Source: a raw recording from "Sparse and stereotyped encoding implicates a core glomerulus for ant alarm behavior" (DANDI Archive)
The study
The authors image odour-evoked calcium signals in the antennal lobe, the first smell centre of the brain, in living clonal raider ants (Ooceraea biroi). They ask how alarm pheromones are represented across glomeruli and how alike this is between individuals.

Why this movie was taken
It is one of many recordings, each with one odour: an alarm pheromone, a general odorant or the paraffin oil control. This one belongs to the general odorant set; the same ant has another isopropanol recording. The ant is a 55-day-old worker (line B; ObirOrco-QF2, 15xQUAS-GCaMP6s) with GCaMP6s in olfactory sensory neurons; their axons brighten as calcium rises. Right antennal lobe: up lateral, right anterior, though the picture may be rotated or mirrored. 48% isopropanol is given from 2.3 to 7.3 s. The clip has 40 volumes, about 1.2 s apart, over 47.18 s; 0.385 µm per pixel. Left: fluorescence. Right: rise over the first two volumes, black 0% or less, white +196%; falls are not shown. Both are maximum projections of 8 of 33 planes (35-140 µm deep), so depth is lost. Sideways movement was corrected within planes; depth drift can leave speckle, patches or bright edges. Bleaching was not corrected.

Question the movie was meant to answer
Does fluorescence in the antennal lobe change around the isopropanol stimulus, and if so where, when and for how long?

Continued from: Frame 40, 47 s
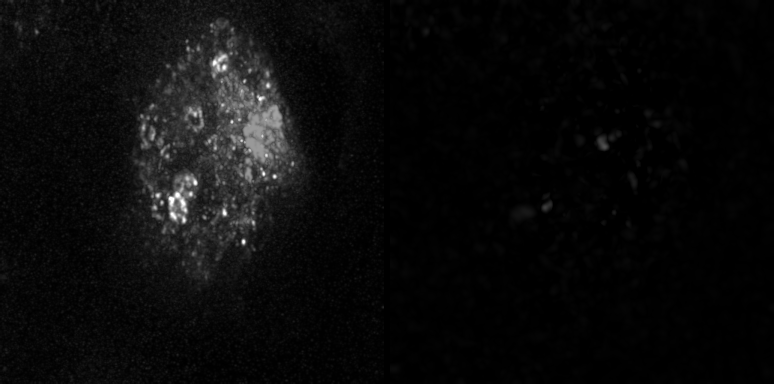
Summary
Olfactory sensory neurons carry odour signals from the antenna into glomeruli of the antennal lobe. Here GCaMP6s reports calcium in their axons and terminals, so the movie shows input to the lobe, not its output. The lobe was at rest at 0 s, and the scattered rises at 2 s soon halved. At about 6 s, during isopropanol, terminals in one small region began to fill with calcium. The rise peaked near 8 s, about 70% over baseline, and by 13 s formed a ring around a dimmer core, probably one glomerulus with a terminal-rich shell. It halved by 17 s. From 18 to 26 s the brain repeatedly shifted in depth, rearranging the resting anatomy and producing strong false rises, the largest at 25 s, yet the ring could be recognised at 21 s and in part at 24 s. After the brain settled at 27 s, a weak ring remained and kept dimming until its outer side reached baseline by about 42 s. No coordinated new input appeared.

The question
The movie answers this largely. Fluorescence did change around isopropanol: one glomerulus beside the uniform patch rose from about 6 s, peaked near 8 s and then declined with a time constant of about 13 s (ring at 13, 21 and 29 s). The same slow decline fits the levels before and after the movements. A bright resting spot near the tip, lost from view at 7 s, is back from 30 s onward while the ring is still visible, so depth offset alone does not explain the late ring. The opposite-tip patch appears only when that spot is out of view, so a second responder there is doubtful. Faint rises toward one end grew and faded with the main responder and may be weak wider input. General dimming makes the exact end uncertain. In a companion recording of this ant with matching anatomy, ethylpyrazine chiefly drove a different site about 13 µm away. The ant's other isopropanol recording sampled a different depth and shows broad weak rises but no matching ring, so the focal response is not yet replicated. Clipping or unshown planes could hide other responders.

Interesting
1. The responding glomerulus brightens as a ring around a dim core. Sensory terminals may occupy mainly its shell, leaving the core to other neurons. Moderately sure of the ring, less of its cause. Test: image single planes without projection, then stain sensory terminals and synapses in the same lobe.

2. Calcium stays raised long after the odour. Companion recordings of ethylpyrazine in this ant and isopropanol in two others also show rises far outlasting the pulse. Lingering odour, continued firing or slow clearance could explain this; in flies, a 5 s odour recruits internal calcium stores in these terminals (PMC3226658). Fairly sure of the persistence, unsure of the cause. Test: measure odour at the antenna with a photoionisation detector, record from the sensilla, and repeat with paraffin oil and depth correction.

3. Isopropanol recruits little here, but much of the lobe in two other ants of the same age. In published work, broad isopropanol responses were frequent in young ants but not in ants of 55 to 60 days (PMC11265976), so individuals may differ strongly. Sure of the difference between these recordings, unsure why. Test: repeat trials at matched depth in more ants.

4. The brain moves in bouts from 18 to 26 s. The same ant first moved at about 19 and 21 s in its other two recordings, one with ethylpyrazine, while the two other isopropanol ants kept still. This points to the individual more than to isopropanol, but a delayed reaction to odour remains possible. Very sure of the movement. Test: film the body and compare bout timing across odour, paraffin oil and no-stimulus trials.

